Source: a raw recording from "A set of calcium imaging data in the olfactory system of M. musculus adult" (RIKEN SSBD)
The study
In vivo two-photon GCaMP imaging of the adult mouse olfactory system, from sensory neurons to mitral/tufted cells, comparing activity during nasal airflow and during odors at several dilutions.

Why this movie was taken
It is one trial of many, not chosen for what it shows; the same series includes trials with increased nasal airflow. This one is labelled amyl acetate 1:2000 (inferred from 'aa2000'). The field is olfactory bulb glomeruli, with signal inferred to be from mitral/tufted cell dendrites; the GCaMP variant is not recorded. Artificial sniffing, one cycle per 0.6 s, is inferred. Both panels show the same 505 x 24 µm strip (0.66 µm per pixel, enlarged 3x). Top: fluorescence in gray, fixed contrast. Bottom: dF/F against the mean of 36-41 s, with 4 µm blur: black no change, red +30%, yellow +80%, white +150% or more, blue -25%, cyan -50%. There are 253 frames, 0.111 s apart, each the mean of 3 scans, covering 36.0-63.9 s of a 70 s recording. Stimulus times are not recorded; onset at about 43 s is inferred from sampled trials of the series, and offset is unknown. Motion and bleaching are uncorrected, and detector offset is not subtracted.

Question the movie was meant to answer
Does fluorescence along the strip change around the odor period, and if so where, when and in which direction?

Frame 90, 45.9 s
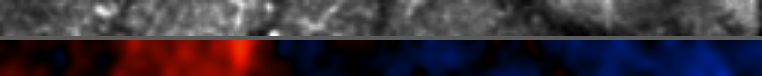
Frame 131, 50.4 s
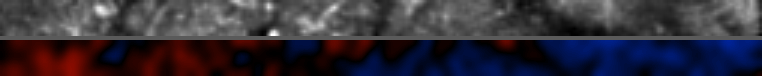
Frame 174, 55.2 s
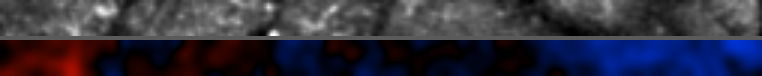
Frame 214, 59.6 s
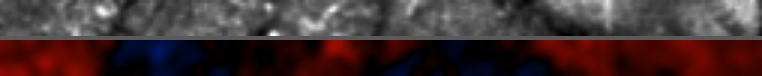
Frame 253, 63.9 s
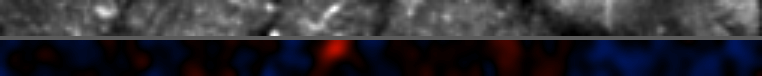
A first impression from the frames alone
One inhalation at the end of the odor period drives the suppressed group above baseline, while the excited group misses its peak. The two groups cycle in step before odor, but at 55.9 s they take opposite signs. The far group is well above its mean, and the opposite end and 100 µm glomerulus are below theirs. The far group's peak shows airflow was still driving the bulb, so the missed peak is not a missed sniff. The excited tufts probably became briefly unresponsive to airflow through receptor-neuron adaptation, depleted release or lingering inhibition, while the far group was released. A shared sniff rhythm split by recent odor history is a short-lived, glomerulus-specific memory.

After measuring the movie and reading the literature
One sniff peak goes missing when odor ends
In one recording, when the odor apparently stopped, a smell-processing spot in the mouse brain that the odor had excited showed no peak for one artificial sniff, while an area the odor had quieted peaked on time and stayed slightly overactive for a few seconds; whether the first spot failed to respond or was only briefly pushed down is not known.

First, what cannot be claimed. This is one odor offset in one trial, with no valve or airflow record and no repeat. A missing sniff peak is seen; a missing sniff response is not established.

Olfactory bulb glomeruli respond to moving air as well as odor. In this recording of presumed mitral/tufted dendrites under artificial sniffing, the 0-60 µm end and the far 365-500 µm group rise and fall with each 0.6 s sniff. Amyl acetate excites the first and suppresses the second, yet both keep following sniffs.

At about 55.7 s, probably when odor was shut off, they part. The excited end, after its largest late-odor peak (+41%), shows no peak for the next sniff and falls to -30%. Its sniff gain, -0.03, is the lowest of 40 cycles outside the onset period, in 6 of 6 columns; the far group answers that sniff on time in 13 of 13 columns, its peak jumping from 0% to +30%. Rhythm and image position are unchanged. The central observation is real in this trial.

Two parts need correcting. The far group's rise lasts six sniffs, not one. The glomerulus near 100 µm skips nothing: it barely followed sniffs before odor, and it loses odor-driven modulation and undershoots. So 1 of 2 excited regions misses a peak.

My later tests weaken the stronger reading. Gain also falls to -0.03 during the steep decline after odor onset, is 0.28 at offset with quadratic detrending, and a normal sniff response plus a brief undershoot fits almost as well (RMSE 0.051) as a reduced response (0.049). Decay with no undershoot fits badly (0.127). The data therefore require a brief suppression below baseline, but not unresponsiveness to airflow.

The airflow movie of the same or nearly the same field is the only contrast: when that excitation ends the first group skips nothing (0 of 1), while the far group dips and keeps following sniffs with reduced gain, 0.63-0.85. Because airflow excites both groups at onset, a pressure pulse alone is a poor, though not excluded, explanation for opposite signs.

Lasting adaptation fits badly: sniff following was enhanced until the last odor sniff and largely returned one cycle later, whereas reported habituation lasts minutes. I favor brief after-suppression in odor-excited glomeruli and release of odor-evoked suppression elsewhere; origin in sensory neurons or bulb is untested. 'Memory' is more than one event supports.

Off responses and complex offset dynamics in mitral/tufted glomeruli are already reported (PMC8474650). What remains new is the one-sniff contrast between neighbors, seen once; the probable source paper could not be opened.

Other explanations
(a) Lasting receptor-neuron adaptation or depleted release, with a truly absent response (the first reader's leading idea): against, sniff gain is 1.22 late in odor, the last odor peak is the largest late one, and gain is 0.73 one sniff later; habituation after 30 s of odor lasts minutes (PMC4585128). A very brief response failure is not excluded (gain-free fit 0.57). About 0.1. (b) Valve-closure pressure or flow change: against, airflow increase excites both groups and rhythm is unchanged; but a flow step combined with odor loss could explain the overshoot, and no flow record exists. About 0.15. (c) Odor-calcium decay to baseline plus a normal sniff response, no undershoot: poor fit for 0-60 µm (RMSE 0.127). About 0.05. (d) Motion, focus, frame fault, saturation: not supported. About 0.02. (e) Slow drift: the far group drifts in the airflow trial, so drift may add to the overshoot, but does not explain a one-cycle switch. About 0.03.

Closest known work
PMC8474650 (passages opened): nearest. Two-photon mitral/tufted output glomeruli in mouse; 62 of 500 measurements had complex dynamics, including on-and-off (28), polarity change (18) and off responses, not seen in input. Same: glomerulus-specific dynamics around odor end. Differs: the passages show no sniff-by-sniff analysis and no hidden sniff peak beside a preserved one. Left as new: that single-cycle contrast within one field, seen once. PMC3578271 (passages opened): OFF and inhibited responses in juxtaglomerular neurons, including isoamyl acetate; different cells, not sniff by sniff. PMC4585128 (passages opened): glomerular habituation for minutes, attributed to sensory neurons. PMC3610170 (passages opened): apparent offset responses caused by sniff changes, a confound weakened here by the unchanged rhythm. PMC6597857 (passages opened): artificial inhalation imaging with suppression; its transient just after odor is attributed to residual odorant, an extra rather than a missing response. PMC13116878 (passages opened): cites airflow responses in about half of sensory glomeruli and 80% of mitral-cell ones. PMC11908152 (passages opened): suppressed mitral/tufted glomeruli; no match for offset or rebound. PMC8127944, PMC7378796, PMC3027679 (passages opened): nothing matching found.

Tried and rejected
Rejected or unsupported: motion or focus shift, duplicate frames, bright-pixel clipping, detector offset; a changed sniff period or missed artificial sniff; decay without undershoot; a strip-edge effect, since 6 of 6 columns agree. Withdrawn from my first draft: the V-shaped residual does not prove that the sniff response was lost, because gain 1 plus a brief undershoot fits about as well, and gain also reaches -0.03 during the steep fall after odor onset. Processing: each frame averages 3 scans (0.111 s, about 5.4 frames per cycle), which blunts peaks but treats both groups alike and is unlikely to hide only one; the 36-63.9 s excerpt does not cut the event; display smoothing and clipping are small. dF/F scaling sets percentages, not the missing peak. Limits: the 85-170 µm gain fit is unusable (pre-odor 1.03±0.78); first registration attempt failed and was redone; all ten searches used, none returned a one-sniff offset gap.

